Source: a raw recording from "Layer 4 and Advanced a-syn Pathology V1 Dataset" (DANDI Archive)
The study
Alpha-synuclein preformed fibrils, which seed Lewy-like aggregates, were injected into mouse primary visual cortex (V1), and neuronal calcium was later imaged there in vivo. The collection follows layer 4 activity 3-6 months after injection, and a later stage of pathology in a second mouse line.

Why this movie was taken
It is one of many runs in the collection, a spontaneous activity run 6 months after injection in a live Scnn1a-Cre:GCaMP8s mouse. The file does not say whether this mouse received fibrils or was a control. GCaMP8s, targeted mainly to layer 4 excitatory neurons, brightens when they fire; it does not label aggregates. Left: two-photon fluorescence, fixed contrast. Right: rise above each pixel's 30th percentile in this clip, 0% (black) to +135% (white); fine speckle is noise and embossed edges are tissue motion. The clip covers 0-59.6 s, an excerpt (raw frames 1552-2151 of 3000, taken at 10 Hz), with 4 raw frames averaged per movie frame (0.4 s), so faster events are blurred. Frames were rigidly aligned (largest shift 6 px), resized and smoothed; bleaching was not corrected. Scale is not recorded; the view may be rotated or mirrored.

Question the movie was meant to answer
Which cells, if any, change in brightness during a spontaneous run, when, and where in the field?

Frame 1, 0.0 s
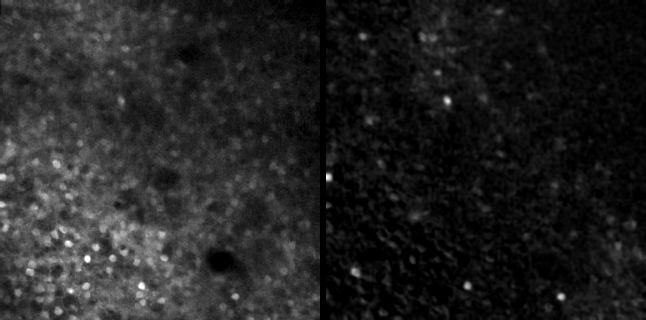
The tissue is living mouse V1, where GCaMP8s is targeted mainly to layer 4 excitatory neurons. These cells normally receive thalamic input and pass it to other cortical layers. Without a visual stimulus, their firing comes from ongoing thalamic and recurrent cortical drive. Spikes open voltage-gated calcium channels, and calcium binding brightens the sensor, whose signal outlasts the spikes themselves. The run asks which neurons fire spontaneously, and whether alone or together. In the wider study, seeded alpha-synuclein aggregates might disturb that balance, but this mouse's treatment is unknown and the sensor cannot show aggregates.

Activity is sparse at this moment. About five cell bodies stand clearly above their own low baselines: two within the densely labelled patch, one at its cut-off edge, one near the large dark gap, and one in the dimmer tissue far from the patch. Many somata in the patch are bright in raw fluorescence yet show little rise, so their brightness probably reflects expression, resting calcium or optical access more than current firing. The embossed texture among them is tissue motion. The dark gaps are probably blood vessels, which lack sensor and shadow tissue beneath. Weak, diffuse rises elsewhere could be neuropil or out-of-focus cells.

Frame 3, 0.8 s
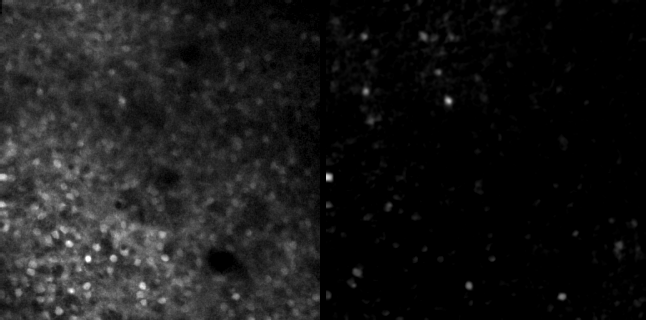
One more neuron has probably begun firing, while the cells already active stay above baseline and mostly fade. The newcomer lies in the dimmer tissue far from the patch: its soma shows little rise through 0.4 s and is distinct by 0.8 s, while its neighbours do not brighten with it. That favours input or excitability particular to this cell over a local synchronous burst, although one step up could still prove brief.

The brightest cell in that tissue and the one at the patch's cut-off edge remain high. GCaMP8s typically decays within a fraction of a second after a single spike, so they are probably still spiking or clearing calcium from an earlier burst. The two patch cells and the one near the dark gap dim, most clearly one patch cell, as expected if firing slows.

The diffuse rise also falls across much of the field. Neuropil quieting could explain this, but the motion texture fades too, so a small focus shift may contribute.

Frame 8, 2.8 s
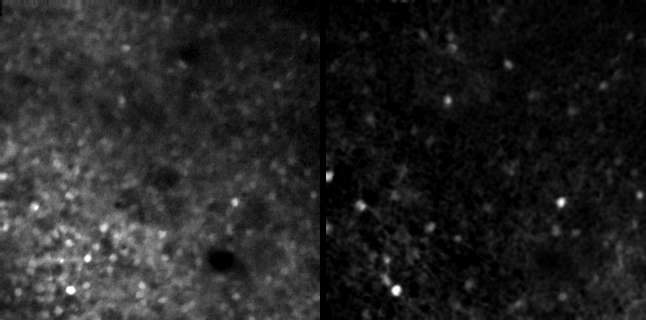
A new, scattered set of neurons has been recruited while most of the earlier ones fall quiet. At 1.6 s several separate somata rise within the same 0.4 s step: one beside the large vessel gap, at least one in the patch, one in the dim tissue and a close pair between them. Such loose coincidence suggests a brief shared drive, thalamic or recurrent, reaching only a few cells, although tissue motion also increases then.

Their courses then differ. The vessel-side neuron climbs by 2.0 s and stays high, so it is probably firing repeatedly, whereas the pair fades. Another patch neuron builds from 2.0 s to become one of the brightest at 2.8 s. Fine branches appear around it at 2.0-2.4 s, perhaps dendrites filling with calcium during spiking, or active neuropil between neighbouring somata.

The 0.8 s newcomer proved brief. The brightest dim-tissue cell persists, and the edge cell falls only at 2.8 s. The weak field-wide haze at 2.8 s could be neuropil or a focus shift.

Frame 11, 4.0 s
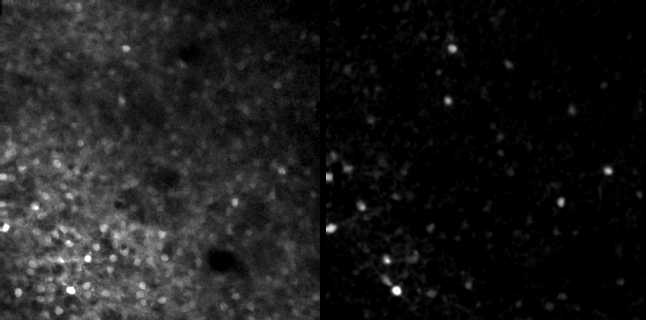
Spontaneous firing passes to another scattered set of neurons, but this time recruitment is staggered. A dim-tissue neuron already weakly active at 2.8 s climbs through 3.2 and 3.6 s, as expected if calcium builds over repeated spikes. By 3.6 s two cells switch on within one step: one at the patch's cut-off edge and one in the dim tissue beyond the vessel-side neuron. A further patch cell strengthens into 4.0 s. Their wide separation and unequal timing fit weak shared drive acting on cells of differing excitability, or independent inputs, better than a local wave.

The vessel-side neuron declines gradually over the whole interval, so its firing is probably tapering rather than stopping abruptly. The brightest patch neuron and the persistent dim-tissue cell stay high, suggesting sustained spiking.

The diffuse haze disappears by 3.6 s while the newly recruited somata brighten, so their rises are unlikely to be neuropil contamination. Whether the haze was neuropil activity or a focus shift remains unresolved.

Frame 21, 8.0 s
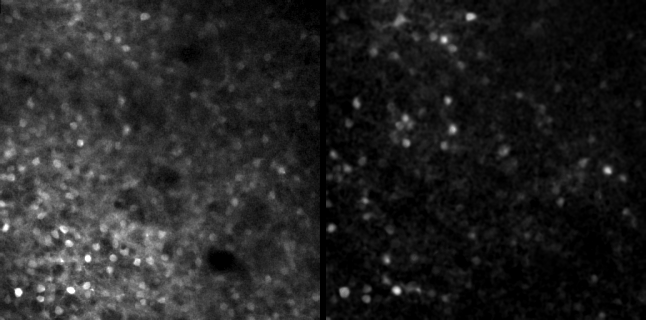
The balance of activity moves from the labelled patch into the dimmer tissue, where recruitment is first gradual and then clustered. Two separate dim-tissue neurons brighten by 6.0 s and hold, suggesting repeated spiking. A third climbs from about 6.8 s, beside the neuron recruited at 3.2 s, which slowly fades; the climber peaks at 7.6 s. In that same step several adjoining somata rise together after only weak signal at that site, and by 8.0 s another cell switches on farther from the patch. Such neighbours could share thalamic input or excite one another, making this the first hint of local co-activation.

A slow focus change is a serious alternative: diffuse signal builds from 5.2 s, and more dim-tissue somata look distinct in raw fluorescence at 8.0 s.

Elsewhere, one patch neuron builds from about 6.0 s, the brightest patch cell weakens but stays active, and the vessel-side neuron falls to about half its 4.0 s level. The neuron beyond it dips, then recovers by 8.0 s, perhaps with renewed firing. A neuron on the far side of the vessel gap is bright at 4.8 s and fades over about 3 s, too slowly for one GCaMP8s transient, so its spiking probably tapers.

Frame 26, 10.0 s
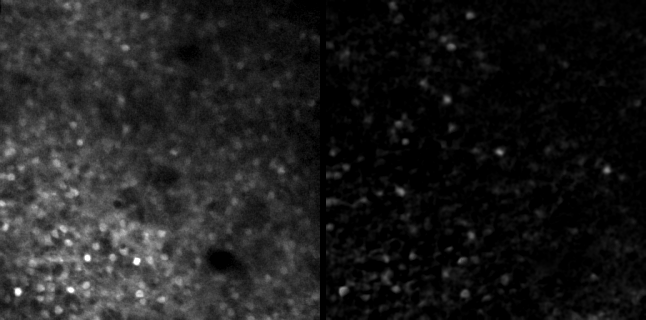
Firing returns to the labelled patch as activity in the dimmer tissue wanes. On the patch's vessel-gap side, one neuron brightens sharply by 8.4 s, with a short process extending from it. Calcium has therefore probably risen in a proximal dendrite as well as the soma, and fainter strands around it at 8.8 s could be finer branches or neuropil. A neighbour begins as a faint ring at 8.4 s and fills in by 8.8 s; the ring fits cytoplasmic sensor around a dim nucleus. Another nearby cell joins by 9.2 s, then all three fade. This staggered onset suggests shared local input or mutual excitation, though neither is proven.

The clustered dim-tissue cells fade over about 2 s, fitting slowing activity. The haze peaks near 8.8 s and collapses at 9.2 s as motion texture increases, so a focus shift may exaggerate their decline. Yet separate cells still switch on: one at the patch border by 9.6 s and one in the dim tissue most strongly at 10.0 s, so spontaneous firing continues.

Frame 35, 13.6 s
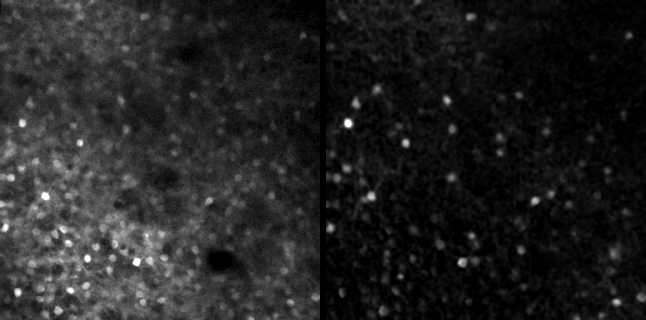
The spontaneous drive now recruits a larger set of neurons that stay active, centred on the patch's border with the dimmer tissue. A cell at the patch's cut-off edge leads by 11.2 s. By 12.0 s three more, separated by quieter neighbours, are bright: two had weak signal at 11.2 s, while the third had almost none. All four remain elevated at 13.6 s, so repeated spiking is likelier than slow decay of one GCaMP8s transient. Two cells near the brightest one strengthen gradually, fitting shared input or recurrent excitation.

The abruptly recruited patch neuron shows thin processes at 12.0 s that reappear along similar paths at 13.6 s, so they are probably its dendrites carrying calcium.

Elsewhere, a neuron beyond the vessel gap builds steadily from 11.2 s, and two dim-tissue cells active at 10.4 s fade as others switch on by 13.6 s. Rises confined to somata, with little haze, argue against a focus shift as the main cause.

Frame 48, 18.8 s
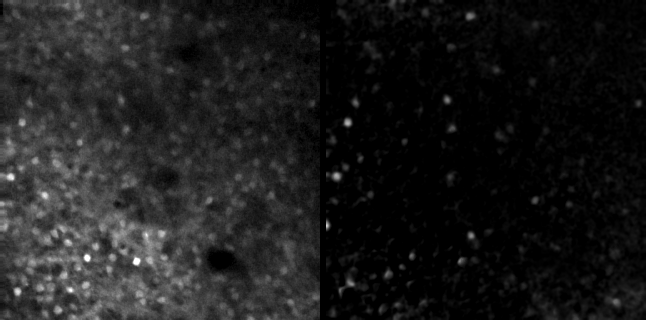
The recruited group first breaks up cell by cell, as expected if neurons are firing on their own schedules, and then nearly all the remaining cells decline together. The patch neuron with dendrite-like processes stays bright at 14.4 s and then dims in steps as the processes disappear, while one border cell declines gradually. The brightest border cell stays high through 17.6 s, so its spiking is probably sustained.

Replacements arise in separate places. On the patch's vessel-gap side, one neuron strengthens from 14.4 s, and a close neighbour, already active, peaks around 15.2-15.6 s; local shared input could explain the overlap. A cell near the cut-off edge climbs by 16.0 s and is still raised at 18.8 s, and a dim-tissue neuron switches on by 16.0 s, then wanes.

From 18.0 s almost every active soma, including the brightest border cell, steps down at once: about 20 clearly active cells at 17.6 s become about six by 18.8 s. Raw fluorescence falls by roughly a tenth and softens. A shared loss of drive could do this, since neuropil fluctuations in layer 2/3 of V1 are coherent across the cortical surface (PMC5519560), but tissue movement or a focus shift is an equal possibility.

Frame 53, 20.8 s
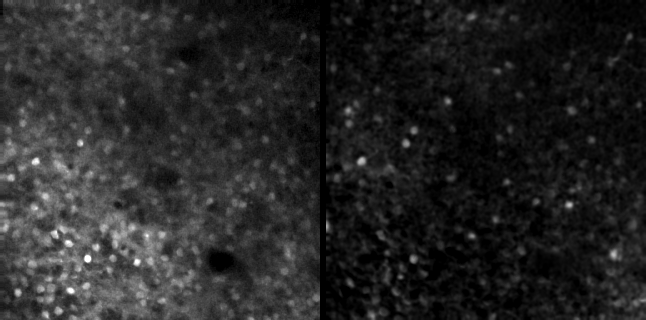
The network comes out of its quiet spell by recruiting a new set of neurons, while the survivors of the earlier set fade. At the patch's border with the dimmer tissue, one neuron starts faintly at 19.6 s and climbs to 20.8 s, as expected if calcium accumulates over repeated spikes. A second switches on abruptly at 20.4 s, and its close neighbour, then only weak, follows at 20.8 s. This staggered local recruitment could reflect shared input or mutual excitation. A dim-tissue neuron and a cell beyond the vessel gap also strengthen, so the drive is not confined to the border.

The active edge cell dims from 20.0 s, and one bright patch soma has lost its rise by then, probably because their firing slows.

A thin process with a bright end appears far out in the dim tissue at 20.4-20.8 s, either an active neurite or one brought into focus. Raw detail sharpens as haze spreads, so refocusing probably adds to the field-wide recovery and strengthens the doubt about collective silencing at 18.8 s.

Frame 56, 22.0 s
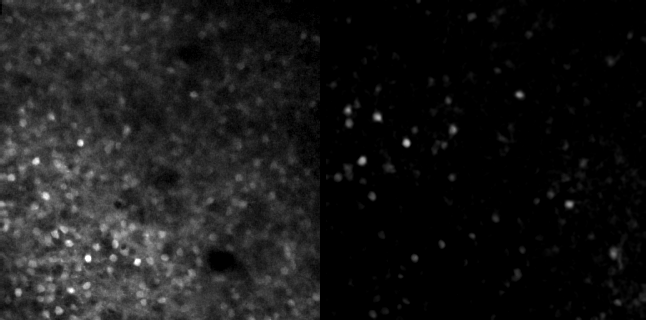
The border recruitment widens, but each neuron keeps its own time course until the whole field begins to fall at the end. One border soma with little rise at 20.8 s is among the brightest by 21.2-21.6 s and dims by 22.0 s, fitting a short spike burst followed by calcium clearance. Of the close pair recruited earlier, one strengthens and stays bright while its partner fades steadily, so mutual excitation, if present, is not enough to keep both firing. Two weaker cells climb more slowly, one in the patch and one in the nearby dim tissue, as does a brighter, isolated dim-tissue neuron that rises through 21.2-21.6 s. Several inputs, or cells of differing excitability, explain this spread better than one local burst.

Diffuse signal and fine strands in the patch, strongest around 21.2 s, are nearly gone at 22.0 s, as is most of the far neurite. Raw fluorescence has then dropped by about a sixth in 0.8 s and nearly all the active somata have dimmed with it. A shared quieting of neuropil and cells or a focus shift could cause this; the brightest somata remain distinct, so their earlier rises were not just background haze.

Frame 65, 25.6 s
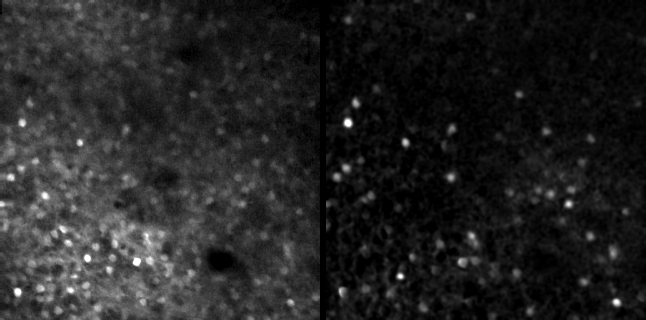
The network falls almost silent and then brings back much of an earlier set of neurons. Through 22.4-22.8 s the dip deepens until raw fluorescence is about a fifth below its 21.2 s level and only a couple of somata remain clearly active, so either cortical drive briefly collapses or the tissue moves. By 23.2 s the field recovers, and the border neuron that led at 12-18 s jumps in one step to a strong rise; it is the strongest cell by 23.6 s and stays near that level, so repeated spiking is likely, while another border cell fades steadily.

By 24.0 s a compact patch neuron, a cell on the patch's vessel-gap side, one in the nearby dim tissue and one far beyond the gap have also risen. By 24.8 s about 17 of 24 neurons active at 16-17 s are raised again. Recurrent connections or a shared input could reassemble the same group, though a return to the same focal depth would also reveal the same cells.

Several adjoining dim-tissue somata rise together around a cell that was already active, a second hint of local shared input. At 25.6 s haze outlines dark somata in the patch, which fits neuropil activity or tissue movement, but the main somata were already bright at 24.4-24.8 s when haze was low.

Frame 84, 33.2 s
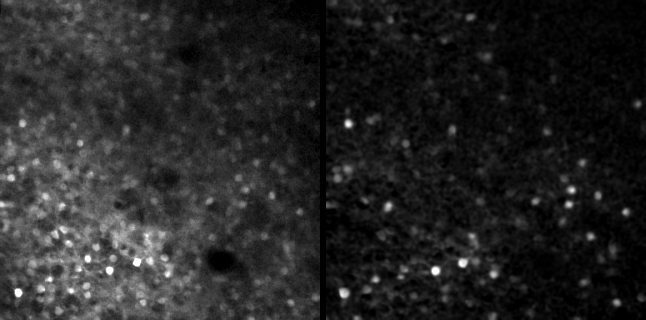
Spontaneous recruitment widens to its largest extent so far, with roughly 30-35 somata clearly active near 30 s against about 25 at 25.6 s, while its membership keeps changing cell by cell over a small core. The strongest border neuron remains high at every step, so it is probably still spiking. Its partner, a second border cell, the compact patch neuron and the cell far beyond the vessel gap all fade gradually, as expected if their firing tapers.

Replacements start at different times. One patch neuron switches on by 28.0 s, peaks near 30.8 s and eases. On the patch's vessel-gap side, two neurons beside a persistently active cell brighten together by 29.6 s, then diverge: one fades, while the other dips and jumps to among the brightest by 33.2 s, probably a renewed burst. Another neighbour joins by 32.0 s. Shared local input could recruit them, but does not set their later firing.

The dim-tissue cluster resolves into individuals with separate time courses, weakening the case for sustained co-activation there. Tissue motion at 33.2 s exaggerates the patch's diffuse rise, but the renewed burst also shows in raw fluorescence.

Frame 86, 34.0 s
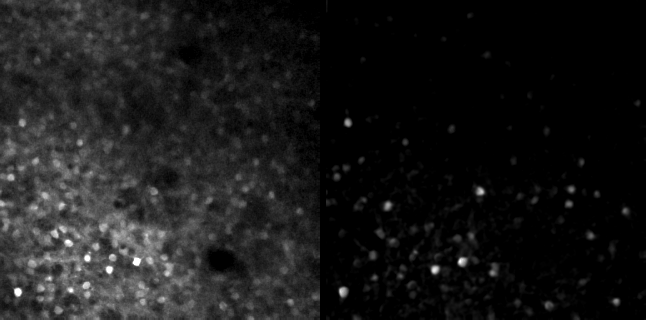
Most of the active network falls at once while a single neuron starts to fire. Between 33.2 and 34.0 s nearly all of about 30 active somata dim, in the patch, along its border, beyond the vessel gap and most completely in the dim tissue, and the whole field loses about 14% of its raw fluorescence. A sudden loss of shared thalamic or recurrent drive could silence cells and neuropil together; neuropil fluctuations in layer 2/3 of V1 are coherent across the cortical surface (PMC5519560). Raw contrast also sharpens against the dimmer background, so a focus shift remains a serious alternative, and the fall is weak evidence that each cell stopped.

Against that fall, a neuron at the patch's border, beside a smaller dark gap, has almost no rise at 33.2 s, is clear by 33.6 s and joins the brightest cells at 34.0 s. A weakly active cell close by does not brighten with it, so the input or excitability is probably particular to this neuron.

The two brightest patch neurons both dim by about a fifth to a quarter yet stay well above baseline, so they are probably still spiking or clearing calcium. Several weaker patch somata remain distinct, with faint strands among them that could be dendrites or neuropil.

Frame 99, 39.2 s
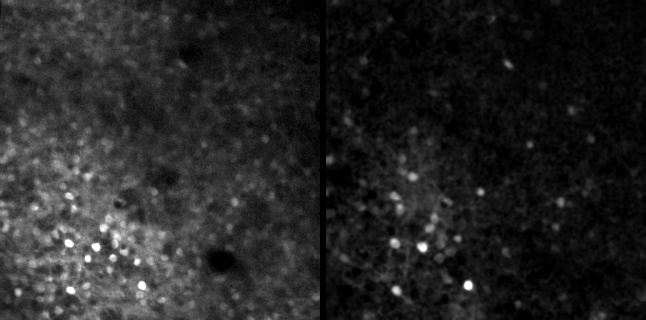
The earlier active set does not return; a new leading neuron takes over, and then part of the patch is recruited almost together. Raw fluorescence reaches its low at 34.4 s and largely recovers by 35.2 s, yet of 26 neurons active at 32.0 s only about three stay clearly raised at 36.8 s. Their firing has probably ceased, unless the tissue settled at a new depth: the pattern of quiet tissue changes too. The two brightest patch neurons lose most of their rise by 35.6 s. The border neuron beside the smaller dark gap strengthens, stays bright through about 37 s, then fades. A different patch neuron, weak at 35.6 s, is very bright by 36.0-36.8 s and holds through 39.2 s, so repeated firing is likely.

Between 38.4 and 39.2 s, several separate patch somata brighten, three strongly, while the leader stays on. A diffuse glow and fine strands appear around them, fitting active neuropil and dendrites under shared thalamic or recurrent drive. This is the clearest local co-activation so far, though tissue movement may inflate the glow and weaker rises. The strongest somata also brighten in raw fluorescence, though a focus change cannot be excluded.

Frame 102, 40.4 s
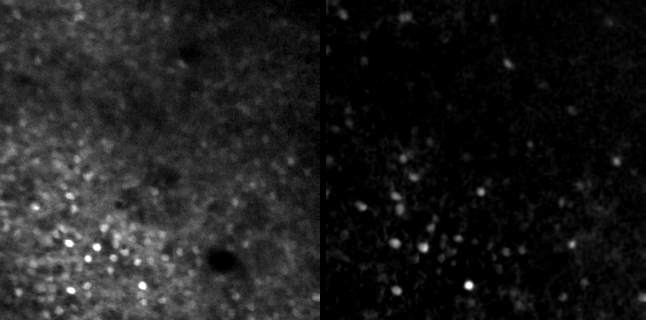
The patch's shared activation subsides unevenly, while isolated neurons elsewhere begin firing. The brightest patch neuron barely changes, so it is probably still spiking. A second strong cell dims from 40.0 s, and a third strengthens at 39.6 s before falling by 40.4 s, as expected if spiking slows at different times. Several weaker neighbours also fade, so any common drive was brief and the cells' later firing is not locked together.

The diffuse glow and strands are mostly gone by 40.4 s, which fits quieting neuropil. Raw fluorescence dims broadly too, however, so movement or a focus shift may exaggerate the decline.

Against that falling background, a neuron on the patch's far side from the vessel gap and another far beyond the gap build from 39.6 to 40.0 s and persist. A cell just beyond the gap switches on at 40.4 s, as does a close pair in the distant dim tissue. Their scatter favours separate inputs over activity spreading from the patch.

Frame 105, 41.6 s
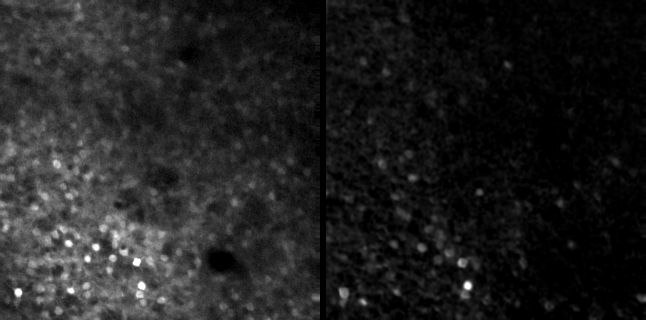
Most of the recently active neurons fall back towards baseline, while one patch neuron keeps firing and a few others begin to brighten. At 40.8 s every active soma dims together as raw fluorescence drops; the leader loses about a sixth and is back by 41.2 s, so its spiking is probably sustained through a brief network lull or tissue shift. The other strong patch somata stay low when the field recovers, as expected if their firing has slowed and calcium is clearing. The cell just beyond the vessel gap, the one far beyond it and the distant dim-tissue pair also fade within about a second, so those recruitments were short.

Near the leader, one soma first shows a one-sided rise at 41.2 s and fills in by 41.6 s. A cell near the patch's cut-off edge and a border neuron also become distinct by 41.6 s. These could be new, separate bursts, and all three look bright in raw fluorescence.

Confidence is limited, however: the crescent-shaped onset, sharper somata and spreading embossed texture indicate tissue movement or refocusing, which could inflate these rises and exaggerate the fading elsewhere.

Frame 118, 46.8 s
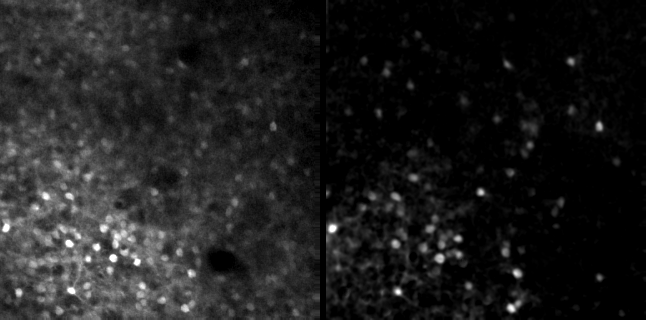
Activity shifts from the long-firing leader to a cluster of neighbours inside the patch, then to separate cells around it. The border neuron beside the smaller dark gap, which led at 34-37 s and had weakened by 41.6 s, is bright again by 42.4 s and stays raised at every step, supporting real, repeated firing. The soma with the crescent-shaped onset becomes one of the brightest cells at 42.0 s and fades by about 44.4 s; the edge cell that appeared with it is gone by 43.2 s. Both courses fit bursts lasting a few seconds better than movement alone.

By 43.2 s several adjoining patch somata rise together. One peaks then and dims, while another keeps only a modest rise until it jumps at 46.8 s, so brief shared thalamic or recurrent drive may have recruited them without setting their later firing. The leader, steady through 44.0 s, fades from 45.2 s, probably as its spiking slows.

A distant dim-tissue cell and two neurons on the patch's vessel-gap side build from about 45 s. Between 46.0 and 46.8 s, a far-patch neuron, one with a dendrite-like process and a dim-tissue cell switch on abruptly. The first and last also stand out in raw fluorescence, so their bursts are probably real, although tissue motion may inflate weaker patch rises.

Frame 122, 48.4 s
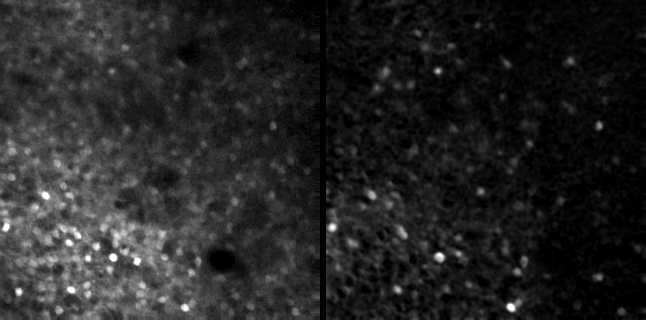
The patch's clustered activation winds down together, then one of its members fires again alone. Through 47.2-48.0 s the adjoining somata dim in small steps at similar rates, as expected if the shared drive has ended and calcium is clearing. At 48.4 s one of them jumps within a single step to become the brightest in the cluster, while its close neighbours stay weak. Its round soma also brightens in raw fluorescence, so a renewed burst driven by its own input or excitability is likelier than a second shared event.

Other neurons keep separate schedules. A soma toward the patch's far side strengthens from 47.6 s, and a dim-tissue cell becomes clear at 48.0 s and persists. The bright cell at the cut-off edge and one on the vessel-gap side stay high, probably still spiking, whereas the latter's neighbour fades. The cell with the dendrite-like process holds through 48.0 s and weakens only slightly at 48.4 s.

Haze builds from 48.0 s and embossed texture spreads at 48.4 s, so the new elongated rises in the patch may be tissue movement.

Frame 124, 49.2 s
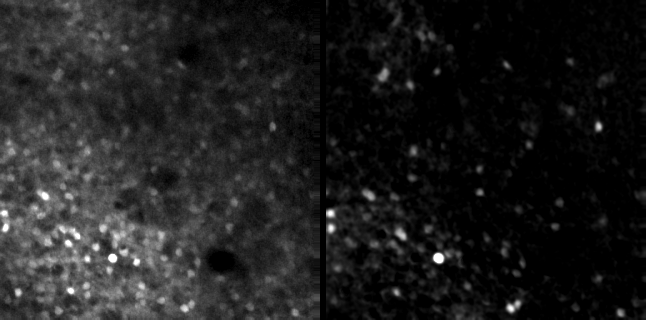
The neuron that re-fired alone at 48.4 s now drives much harder: its calcium signal climbs steeply by 48.8 s and stays at the top of the display range at 49.2 s. Its round soma also brightens in raw fluorescence. A maintained rise after a fast onset fits a sustained high-rate burst, and its immediate neighbours stay weak, so it is not visibly pulling them along. An elongated rise nearby in the patch, probably one or two touching somata, peaks at 48.8 s and then eases.

Elsewhere, a second cell at the cut-off edge climbs from weak at 48.4 s to strong at 48.8 s and brighter still at 49.2 s, beside the one already active. A soma beyond the patch border switches on by 48.8 s and persists slightly more faintly. Far out in the dim tissue, one neuron wanes as another nearby strengthens, again separate schedules.

Haze drops across much of the field while irregular strands appear in the far dim tissue; tissue movement could produce both, so the fading of weaker vessel-side cells is uncertain.

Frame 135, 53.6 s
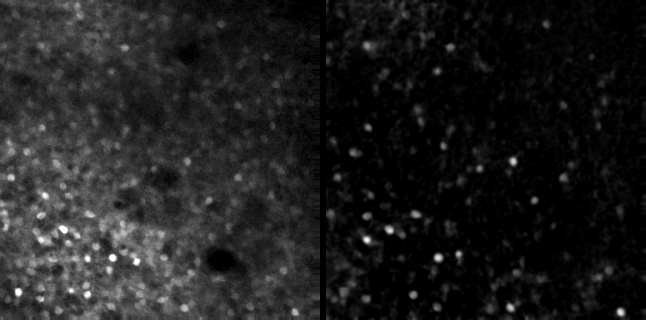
The hardest-driven patch neuron ends its burst gradually as activity moves to individual cells around it. Its soma stays at or near the display maximum through 52.8 s, about 4 s in all, then dims by 53.6 s without reaching baseline, as expected if its spiking slows and calcium clears; its true peak is hidden by that maximum. A close neighbour, only faint at 49.2 s, is clear by 50.0 s and outlasts the peak, so the earlier view that nearby cells were unaffected needs softening: a delayed synaptic influence or shared input is possible, though one pairing proves neither.

The elongated patch rise now resolves into two touching neurons: one leads at 49.2 s, then its partner takes over by 50.8 s, so contact does not synchronise them. Another nearby soma builds from 52.0 s and stays bright.

The edge pair fades, while two neurons beyond the smaller dark gap strengthen at different times and a far cell beyond the large vessel gap jumps at 52.4 s. These somata stay distinct as haze clears, which supports separate firing schedules.

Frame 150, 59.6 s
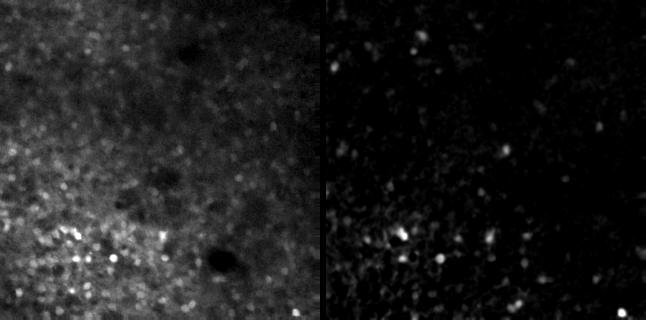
The patch passes its strongest firing between near neighbours, and some neurons fire a second time. One bright patch soma fades as another, only faint at 54.4 s, brightens by 55.6 s, peaks at 57.6 s and then declines, fitting a burst followed by calcium clearance. The first soma recovers by 59.6 s, so its own burst probably resumes. A touching group beside them and a separate patch soma toward the vessel gap build from 58.4 s, perhaps through shared input. Both brighten in raw fluorescence, but dark-and-bright embossing means tissue movement may inflate them.

Near the smaller dark gap, one neuron fades from 54.4 s, while its neighbour rises briefly then and again at 59.6 s. A dim-tissue cell is abruptly bright at 55.6 s and wanes by 59.6 s as a neighbour takes over. Raw detail softens late, so other dim-tissue losses are uncertain.

To its end, the run shows scattered, shifting activity with brief local overlap; it cannot say whether synuclein pathology shaped this.

